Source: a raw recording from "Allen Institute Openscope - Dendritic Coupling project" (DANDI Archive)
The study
Awake head-fixed mice, free to run on a wheel, watched Gabor-patch sequences and natural movies while a dual-beam two-photon mesoscope recorded two depths of visual cortex at once. The collection was made to ask whether coupling between apical dendrites and cell bodies depends on how well visual input matches predictions.

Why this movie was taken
It is one recording of many, not chosen for what it shows, and may be uneventful. Male mouse 634402 (Cux2-CreERT2;Camk2a-tTA;Ai93, 106 days old), anteromedial visual area. GCaMP6f in layer 2/3 pyramidal neurons brightens when calcium rises with activity. Left panel: nominal depth 49 µm, aimed at apical dendrites (may include upper somata). Right: 182 µm, aimed at cell bodies. A bright cell can ghost at the same spot in the other panel. Blank screen 0 to 9.9 s, then regular Gabor sequences to 42.6 s (four 0.3 s images and a 0.3 s blank, every 1.5 s), no violations. Running speed 0 throughout. 160 frames over 42.56 s; each averages 3 raw frames taken at 11.2 Hz, blurring fast changes. Motion-corrected and denoised by the authors; contrast fixed but set separately per panel; gamma 0.7. Scale not recorded; the view may be rotated or mirrored.

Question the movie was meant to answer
Which structures at each depth change brightness, when, and is there any relation to the stimulus or between the two planes?

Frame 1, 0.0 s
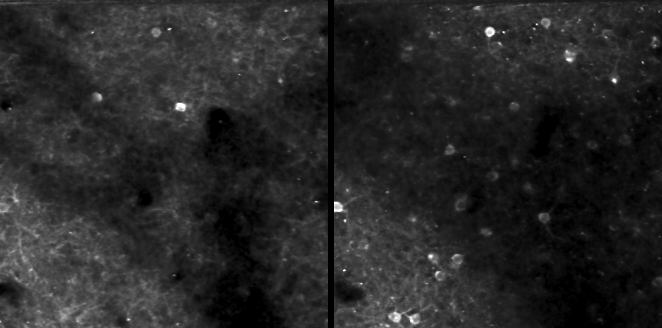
These layer 2/3 pyramidal neurons send apical dendrites toward the brain surface, where the tufts receive long-range feedback and neuromodulatory input, while the deeper cell bodies and basal dendrites take in more feedforward and local drive. Spikes open voltage-gated calcium channels, and dendrites can also gain calcium through NMDA receptors or local spikes. GCaMP6f reports these rises with a decay of hundreds of milliseconds. The recording asks whether the two compartments activate together, and whether predictable Gabor sequences engage them.

At the shallow depth, fine processes weave a dense neuropil, with a branching dendrite resolved near one edge. At the deeper plane, scattered cell bodies appear mostly as rings, because the sensor is largely excluded from their nuclei. Dark patches in both planes probably mark vessels and their shadows. Several dim round profiles in the shallow plane match bright deeper somata in position, so they are probably ghosts; the brightest shallow cell likewise has a faint deeper counterpart.

The mouse is still and the screen is blank, so any activity now is spontaneous. A few somata are much brighter than their neighbours, but one frame cannot separate ongoing firing from high sensor expression or chronically raised calcium. This is the reference for later changes.

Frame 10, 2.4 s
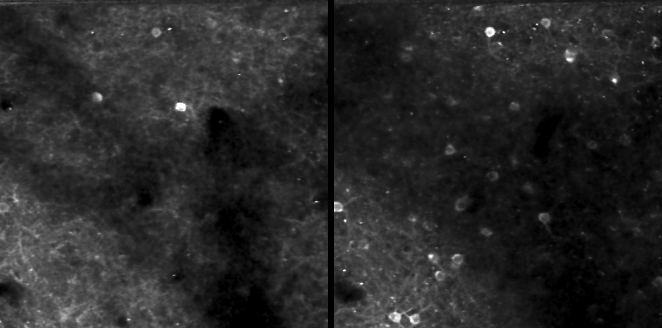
Spontaneous activity stays sparse while the mouse rests before a blank screen, but it already reaches both planes. In one deep soma at the edge of the field, beside the brighter neuropil, GCaMP6f climbs to about 0.3 s and is near baseline by about 0.8 s, as expected of a short spike burst followed by calcium extrusion. The tissue beside it holds steady, so a shift in focus is unlikely. A faint profile at the matching shallow position follows it and is more likely the soma's ghost than its own apical tuft.

Near 1.9 s, long thin processes to one side of the paired bright deep somata brighten for about half a second, and so does a shallow process cut off by the field edge. That shallow signal is several times stronger than anything at the same deep position, so it is not a ghost. The two could be dendrites of one cell or of cells sharing an input; a single coincidence cannot separate these.

The other bright somata and the brightest shallow cell hold nearly steady. Because GCaMP6f decays within hundreds of milliseconds, such constant brightness favours high expression or chronically raised calcium over single bursts, though display saturation could hide changes. Most shallow neuropil and the resolved dendrite stay quiet.

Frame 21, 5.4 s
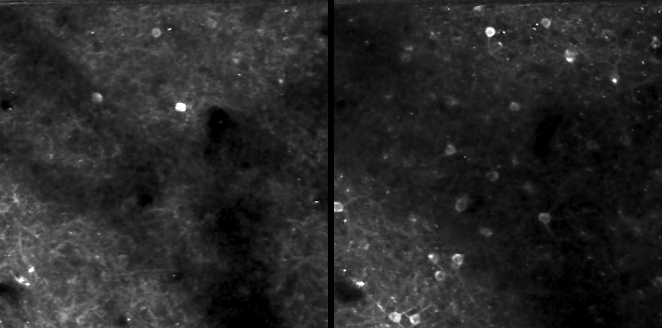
The shallow layer now produces a strong, abrupt local event. A thin process beside the vessel shadow, near the resolved dendrite, flares in two or three closely spaced patches within about half a second of steady baseline. Dim puncta already marked these spots, so an existing structure has probably gained calcium rather than a new object drifting in. That fits a local dendritic event, NMDA-receptor driven or regenerative, or a spike invading one branch. Near 3.7 s a few other short shallow processes had brightened more weakly.

The wider neuropil and the resolved dendrite do not join in, which argues against a field-wide surge. At the same place the deep plane brightens about as strongly, too much for a ghost when even the brightest shallow cell leaves only a faint deep counterpart. A dendrite running between the two depths probably gained calcium in both. A few deep puncta near the paired bright somata brighten as well, with no shallow match. So does the upper ring-shaped soma of the three-cell cluster, modestly, which could mean a few spikes.

The screen is still blank, so this is spontaneous. It is a candidate for activity shared between depths, though no dendrite is traced from one plane to the other.

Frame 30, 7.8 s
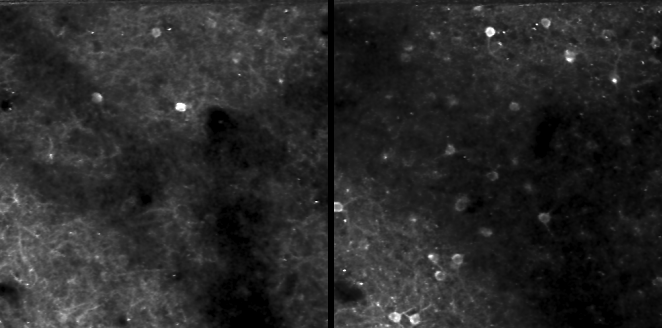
The shallow process beside the vessel is clearing its calcium after the flare. Its patches stay in place and dim together, most steeply between about 5.9 and 6.2 s, and are near baseline by 7.8 s, apart from a slight rebound just before 7.0 s that is too small to call a second event. A fixed position and a roughly one-second fall fit calcium being pumped out while GCaMP6f unbinds it, and make drifting autofluorescent material less likely. A local dendritic event or a spike entering that branch both remain possible.

The matching deep spot fades in step. Since it was about as strong as the shallow patches, one dendrite passing through both planes explains this better than a ghost. The deep puncta near the paired somata dim too; they could belong to the same cell, but nothing here traces that connection. The nearby resolved dendrite and neuropil stay steady.

At 7.0 s one of the paired deep somata brightens for about half a second, probably firing a few spikes; display saturation hides the true size. By 7.8 s another shallow process, farther from the vessel, brightens slightly at one punctum, together with a deep spot directly beneath it. The screen is still blank, so this activity is spontaneous.

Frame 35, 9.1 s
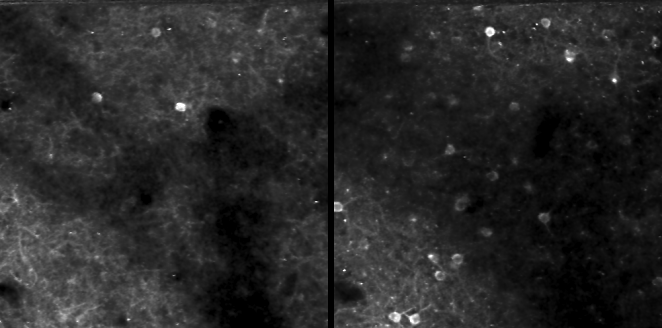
A short shallow process completes a brief calcium event of its own. Along one thin stretch and its bright punctum, GCaMP6f climbs from 7.8 s to a peak near 8.0 s, then falls within about half a second. The fast rise and slower fall at a fixed site fit a local dendritic event or an invading spike. A deep spot beneath the punctum peaks with it and is nearly as strong, far brighter than the trace left in the deep plane by other shallow structures, so it is probably not a ghost. It could be the same dendrite crossing the deep plane.

Around 8.3 s, one of the paired deep somata beside the brighter neuropil brightens along with an attached process, then has mostly faded by 8.8 s, as expected if it fired a few spikes. Three shallow puncta near that position also rise at 8.3 s. The one above the soma may be largely its ghost, but the two on either side have almost no deep counterpart. These two could be the soma's own dendrites, making this a candidate for coupling. A round shallow cell brightens around 8.3 to 8.6 s, probably a response in an upper soma.

By 9.1 s another thin shallow process near the field edge is becoming visible. The screen is still blank, so all of this is spontaneous.

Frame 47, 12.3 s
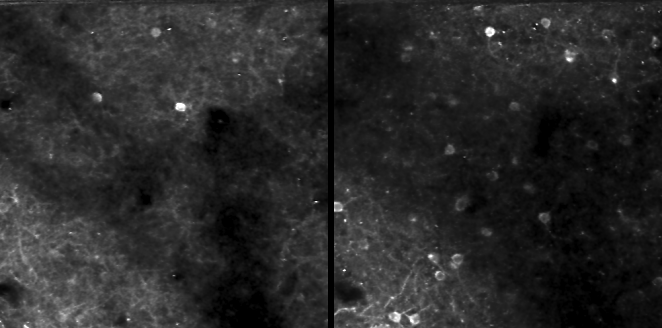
The Gabor sequences have begun, and the local circuit shows no field-wide response, only scattered local events. The short shallow process with the bright punctum flares again, peaking near 10.4 s and nearly back to baseline by 11.2 s, consistent with a brief local dendritic event or an invading spike. The site is quiet at the equivalent moment of the second sequence, and it seems to be the one that flared near 8.0 s before a blank screen, so coincidence remains likely here. The deep spot beneath it flares too, again as strongly as the punctum, which favours one dendrite crossing both planes over a ghost.

At the deeper plane, the long thin processes near the paired somata flash twice, at 11.0 and 12.3 s, each time fading within about half a second. These are calcium transients in deep dendrites rather than a focus change, because they reverse quickly at fixed positions. The shallow process at the field edge that flashed with them near 1.9 s does so again both times, so one cell's dendrites, or cells sharing an input, may span the planes. A deep ring-shaped soma beside a dark patch brightens at 11.0 s as well.

Both flashes come about 0.9 to 1.1 s into a sequence. That hints at a response late in the sequence, though the 1.9 s flash had a blank screen.

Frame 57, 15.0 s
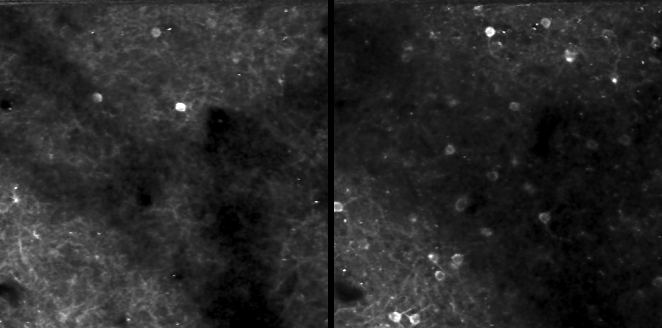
Several shallow processes in the brighter neuropil gain calcium at nearly the same moment. By 15.0 s a small branched structure at the field edge and a short kinked process nearby have flared, and a thin stretch beside or along the resolved dendrite brightens more weakly; at 14.5 s all were near baseline. Closely timed patches could be branches of one tuft invaded by a spike or regenerative event, or separate dendrites sharing input, but no connection is visible. The surrounding neuropil does not flare. One of the paired deep somata is bright from about 14.5 to 14.7 s, just before them, so it is a possible but untraced partner.

Near 13.9 s the long deep processes flash for a third time and clear within about half a second, again with the shallow process at the field edge. All three flashes come about 0.9 to 1.1 s into successive sequences, which makes a response late in the sequence more plausible. In a related Gabor study, patch locations stayed fixed within a session while the mean orientation varied between sequences (PMC10860604), so a tuned cell need not answer every one.

Around 13.7 s a few short shallow processes in the opposite part of the field brightened too, and were gone by 14.2 s. The 13.7 and 15.0 s shallow flares fall at different phases and are not shown to be visual responses.

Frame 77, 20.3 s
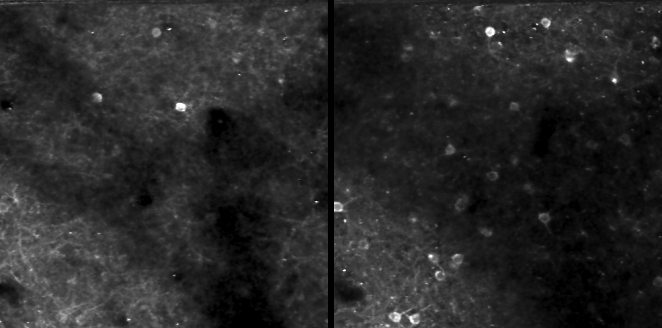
A deep pyramidal neuron now gives a strong somatic-plane event. In the three-cell cluster at the margin of the brighter neuropil, GCaMP6f brightens strongly at 16.9 s, after looking ordinary at 15.8 s, and is near baseline by 17.7 s. Such a brief rise suggests a short spike burst. The lit structure is probably a dimmer neighbour overlapping the upper ring-shaped soma, because the ring itself does not change; that ring had brightened alone near 5.4 s.

The long deep processes flash weakly at the same moment, and a small deep spot near them does too, at about 1.0 s into the sequence, the same phase as the earlier flashes. A shared input late in the sequence could drive them. The intervening sequence and the next one evoke no such flash, so any response is unreliable.

The short shallow process with the bright punctum flares again near 16.3 s, less strongly than at 8.0 s, together with the deep spot beneath it. It comes earlier in its sequence, so its timing differs from that of the deep processes. The shallow branches active at 15.0 s have dimmed by 15.8 s, as expected from calcium clearance. No shallow dendrite clearly flares with the 16.9 s cell, beyond its faint ghost, so its tuft may lie elsewhere. Another deep soma near the far edge brightens weakly near 20.3 s.

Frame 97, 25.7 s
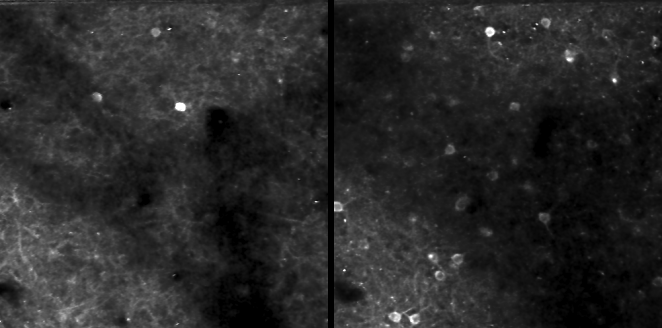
The layer 2/3 network is mostly quiet through about three and a half more Gabor sequences, with two brief exceptions. Near 21.4 s the long deep processes flash again, with the shallow process at the field edge that has accompanied them before. This flash also comes about 1.0 s into its sequence, while the sequences around it evoke none. The pairing across depths has now recurred several times, which makes a shared cell or shared input more likely than chance.

Near 22.8 s one point on a thin, straight shallow process beyond the vessel brightens for about half a second, with a weaker, roughly depth-matched deep signal. The rest of the process barely changes, so this is a local calcium event or a small stretch of a weakly invaded branch.

The brightest shallow cell fills in and becomes more uniformly bright from about 23 s, and stays brighter to 25.7 s. Its faint deep match strengthens in step, so the change is real despite display saturation. A sustained calcium rise and a small focus shift remain possible, since a ghost follows its source in either case. A few deep somata also change slowly in both directions, which fits slow tissue movement in depth.

There is no field-wide response to the sequences, though weak or very brief events could be missed.

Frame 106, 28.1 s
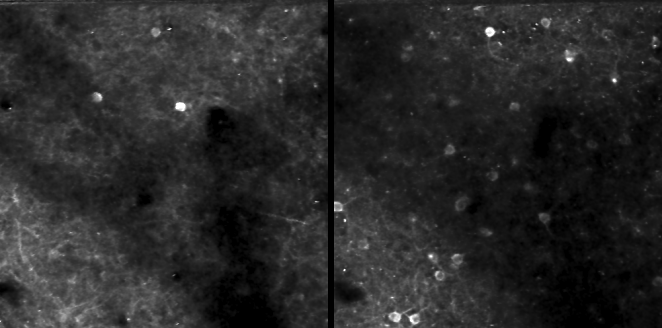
A shallow dendrite-like process beyond the vessel switches from quiet to active at the end of this stretch. It is the thin, straight process that flickered at one point near 22.8 s. It stays dim through 27.8 s, then starts to brighten along its length by 28.1 s. The jump at a fixed place is more likely calcium entering, from a local dendritic event or an invading spike, than slow focus drift.

It is not alone. A few separate shallow puncta on the same side of the field, an oblique process nearer the far edge and a curved process over the end of the vessel shadow are also brighter at 28.1 s; the last two had been rising gradually. They could belong to one tuft or share an input, but no links are visible; a brief focus shift is less likely because the neuropil around them holds steady.

In the deep plane, one dim profile brightens weakly near 26.2 s and fades by about 26.8 s, and the upper ring-shaped soma of the three-cell cluster brightens weakly near 27.3 s, possibly small somatic responses. No deep soma flares at 28.1 s. The shallow event comes just after a sequence starts, near 27.9 s, but the previous start, near 26.4 s, evoked nothing similar there, so stimulus locking is unproven.

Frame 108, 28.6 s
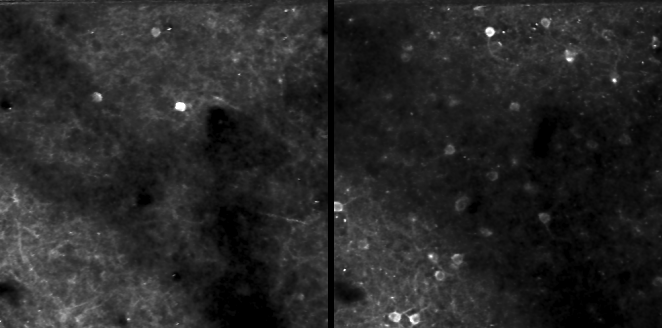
A group of shallow dendrite-like processes passes the peak of a shared calcium event. The straight process beyond the vessel, already brightening at 28.1 s, peaks along its length at 28.4 s and has clearly dimmed by 28.6 s. This rise and fall at a fixed place supports a real transient.

The curved process over the end of the vessel shadow, near the brightest shallow cell, follows the same course: both have made roughly a quarter of their rise at 28.1 s, peak at 28.4 s and fade by 28.6 s. Two small puncta on the same side of the field rise and dim with them. This synchrony fits branches of one tuft invaded by a spike or regenerative event, or separate dendrites driven by one input; frame averaging cannot resolve which moved first.

No deep soma shows a matching burst, so the parent cells remain unknown. Between 28.4 and 28.6 s the whole shallow neuropil also dims by a few per cent, more weakly at depth, which could be a small movement or the end of diffuse activity; it is far too small to explain the flares. Everything falls within one Gabor sequence, but a single overlap does not establish a visual response.

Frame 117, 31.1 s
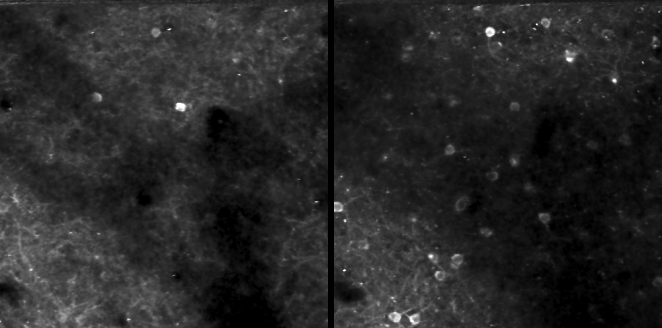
The two shallow processes that flared near 28.4 s are now clearing their calcium. The straight process beyond the vessel is near baseline by 28.9 s and the curved one over the end of its shadow by about 29.4 s. This decay fits calcium extrusion and GCaMP6f unbinding. Neither flares again comparably through the next full Gabor sequence, which weakens the case for a reliable stimulus response at these sites.

By 31.1 s a compact deep profile beside the dark region stands out, having jumped in brightness over the last half second. No shallow match appears, so it is probably a small deep soma or dendrite gaining calcium. On the other side of the field, the deep spot beneath the short shallow process with the bright punctum also brightens, while the process itself is only beginning to. A spot that leads and outshines its shallow partner is not a ghost of it; a dendrite crossing both planes fits better.

The brightest shallow cell regains a darker interior from about 30 s, and its deep match has weakened again. That ends the brightening seen from about 23 s, but a slow calcium fall and reversible focus drift would look alike.

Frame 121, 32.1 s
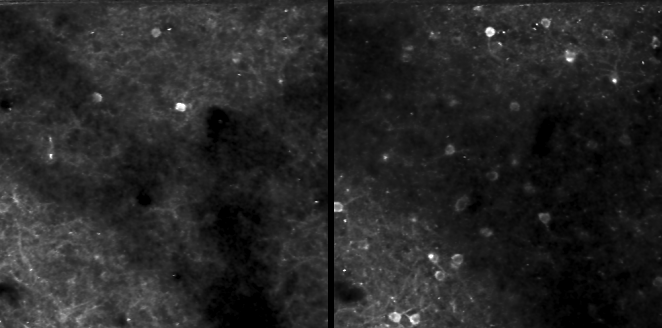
A short shallow process with a bright punctum undergoes another calcium event, probably at the same site that flared near 8.0, 10.4 and 16.3 s. GCaMP6f is already rising at 31.1 s, climbs steeply to about 31.6 s, stays high at 31.9 s and starts to fade by 32.1 s. The stretch and punctum brighten together while the surrounding neuropil holds steady, which fits local dendritic excitation or a spike invading that branch. The broader peak could mean repeated inputs or spikes.

The deep spot beneath it peaks near 31.6 s and dims sooner. It is as strong as the shallow punctum or stronger, and other shallow processes, including this one's own thin stretch, leave almost nothing in the deep plane. So it is probably real, most simply the same dendrite crossing the deep plane on its way up, although no continuous path is imaged. Its partnership with the shallow punctum in every event is strong evidence of activity shared between depths.

The compact deep profile beside the dark region has mostly faded by 31.6 s, completing a transient that favours calcium clearance over lasting drift.

The shallow flare peaks about 0.7 to 1.0 s into a Gabor sequence, later than at 10.4 or 16.3 s. With its blank-screen event and its silence in many sequences, this argues against stimulus locking at this site.

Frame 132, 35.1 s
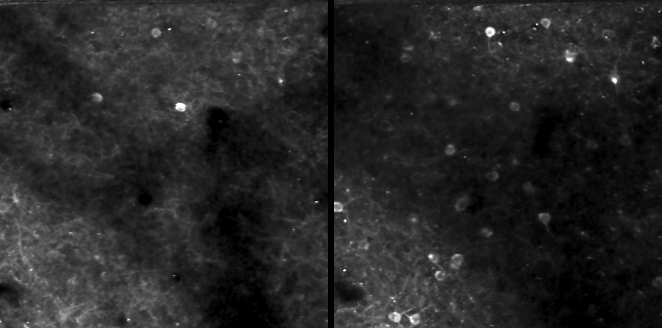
A bright deep pyramidal neuron fires what is probably a short spike burst. This soma, one of the persistently bright ones far from the denser neuropil, brightens across its body at 32.7 s and is close to its earlier level by 33.2 s. Its neighbours hold steady, so a focus shift is unlikely. The cell can still raise calcium above its high resting brightness, so high expression or a raised baseline does not mean it is silent. The depth-matched shallow profile brightens with it, but its rounded shape suggests a ghost rather than an apical tuft.

Then, at 33.5 s, the deep cell in the cluster that burst at 16.9 s flares again nearly as strongly. The long deep processes, the small deep spot near them and the shallow process at the field edge flash at the same moment, and the processes and their shallow partner flash again at 34.8 s. Both times fall about 0.9 to 1.1 s into a sequence, as every earlier flash of these processes during the stimulus did. Such clustering favours an occasional, stimulus-timed response late in the sequence, in one cell's dendrites or in several sharing an input.

At 35.1 s a compact deep cell near the first soma, with an attached process, brightens along with its own shallow match, probably a ghost.

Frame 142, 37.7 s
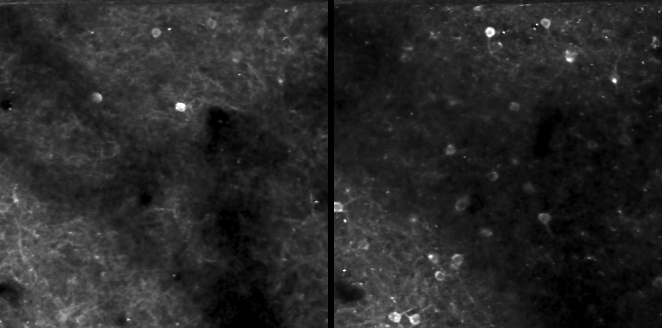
The compact deep pyramidal cell that was active at 35.1 s clears its calcium. Its body and attached process stay bright to about 35.6 s, then fall, and are near their earlier level by about 36.4 s, which fits a brief spike burst followed by extrusion and GCaMP6f unbinding. Its small shallow match fades over the same period, again favouring a ghost over an apical dendrite.

The shallow layer then stays quiet until several thin processes brighten between 37.2 and 37.7 s: a short upright one near the field edge, oblique ones in the neuropil beyond the vessel and, more weakly, the curved one over the end of its shadow. They could share an input or belong to branches of one tuft. However, fine processes sharpening together could also mean a small focus shift, so their decay will matter. The edge process appears most abruptly, making it the best candidate for calcium entry.

No deep soma flares strongly with them. They appear about 0.8 s into a sequence, without a similar group response in the preceding one.

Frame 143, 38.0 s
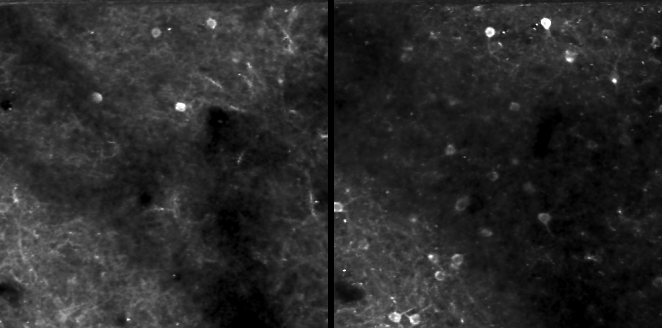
A deep pyramidal neuron and many shallow dendrite-like processes now gain calcium together, the most widespread event shared by the two planes so far. The soma, near the far edge beside another bright cell, looks ordinary at 37.7 s and brightens across its body at 38.0 s, while its neighbour holds steady, consistent with a spike burst. Its round shallow match brightens too, probably a ghost.

The thin shallow processes are different: a branched one, several oblique stretches, the curved one by the vessel and the edge process flare well away from that soma, with no matching deep lines. They could be branches of one tuft invaded by backpropagating spikes or a regenerative event, or dendrites of several cells sharing an input. No link to the soma is traceable. The neuropil barely changes, weakening the focus-shift explanation for the 37.7 s brightening.

The edge process rose before the soma visibly did, but averaging leaves the order uncertain. The event comes about 1.1 s into a sequence, the same phase as the recurring flashes of the long deep processes. The small deep spot that flashed with them at 16.9 and 33.5 s lights up again, and the processes themselves rise slightly. A shared late-sequence input is therefore possible, though one event of this size cannot show it.

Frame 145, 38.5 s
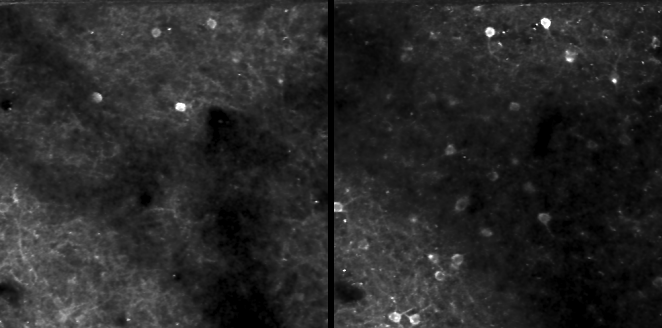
The shallow dendrite-like processes that flared together are now clearing their calcium together. The branched one, the oblique stretches, the curved one by the vessel and the edge process are all partly dimmed at 38.3 s and near baseline by 38.5 s, while the neuropil around them holds steady. This shared fall supports true transients over the focus shift suspected at 37.7 s, with calcium extruded while GCaMP6f unbinds it. A short process over the vessel shadow is almost gone by 38.3 s, perhaps because a smaller calcium load cleared sooner.

The deep soma near the far edge stays close to display saturation, but its shallow ghost dims by 38.5 s, suggesting that the soma is also recovering. A small deep process across the field fades too, with no clear shallow match. Matching time courses fit one cell and its tuft, but equally several cells sharing an input; coupling stays a candidate.

The decay spans the blank and the start of the next sequence, near 38.4 s, which has not visibly re-evoked the flare so far.

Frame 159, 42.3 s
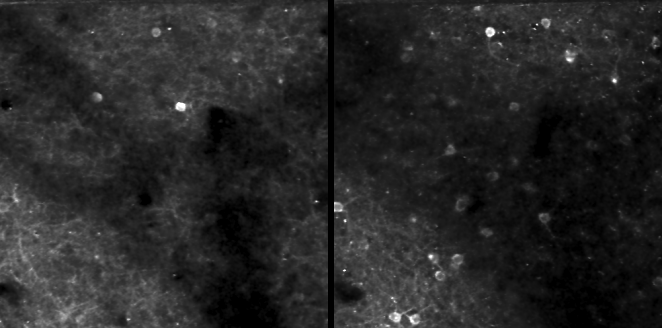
The deep pyramidal neuron near the far edge finishes clearing the calcium from its burst. Its soma is still bright at 39.1 s and has returned to a modest ring by 39.9 s, while its round shallow match fades too, as expected of a ghost. The thin shallow processes that flared with it were near baseline by 38.5 s. A soma's smaller surface-to-volume ratio could explain its slower recovery, but so could longer firing or separate parent cells, so coupling in that event stays unproven.

At 39.9 s a new pair of short shallow processes, a forked one and a small branch nearby, brightens, and both have largely faded by 40.4 s, consistent with a brief dendritic event. A compact deep spot rises and falls over the same frames. It lies a little to one side of the branch and is brighter, so it is not the branch's ghost; it could be the trunk of the same cell or another active cell. This flare coincides with a sequence onset, perhaps too early for a visual response, and nothing comparable is seen near the next onset at 41.4 s.

The long deep processes stay quiet through these last sequences, so whatever drives them late in some sequences does not act in every one.

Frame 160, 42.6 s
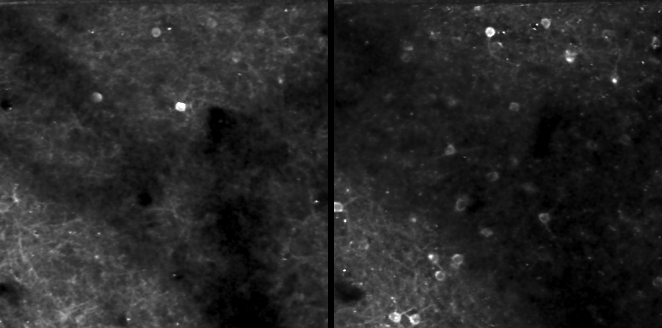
The layer 2/3 network stays at rest as the recording closes: no soma or dendrite shows a clear calcium rise or fall between 42.3 and 42.6 s. The small branched process at the field edge, the resolved dendrite and the bright shallow puncta all hold steady, and the faint overall softening of the neuropil is no larger than frame-to-frame flicker. The bright deep somata keep their levels too, as expected of high sensor expression or raised resting calcium.

The quiet is still informative. This interval covers the last image of a Gabor sequence, the phase at which the long deep processes repeatedly flashed and the group flare came at 38.0 s, yet none of them is active now. Whatever tied those events to this phase is therefore unreliable from one sequence to the next, as a selective response to variable images would be. Several events have joined the two planes: the repeating pairs of deep and shallow processes and the 38.0 s flare. Untraced coincidences cannot separate a cell driving its own dendrites from several cells sharing an input.

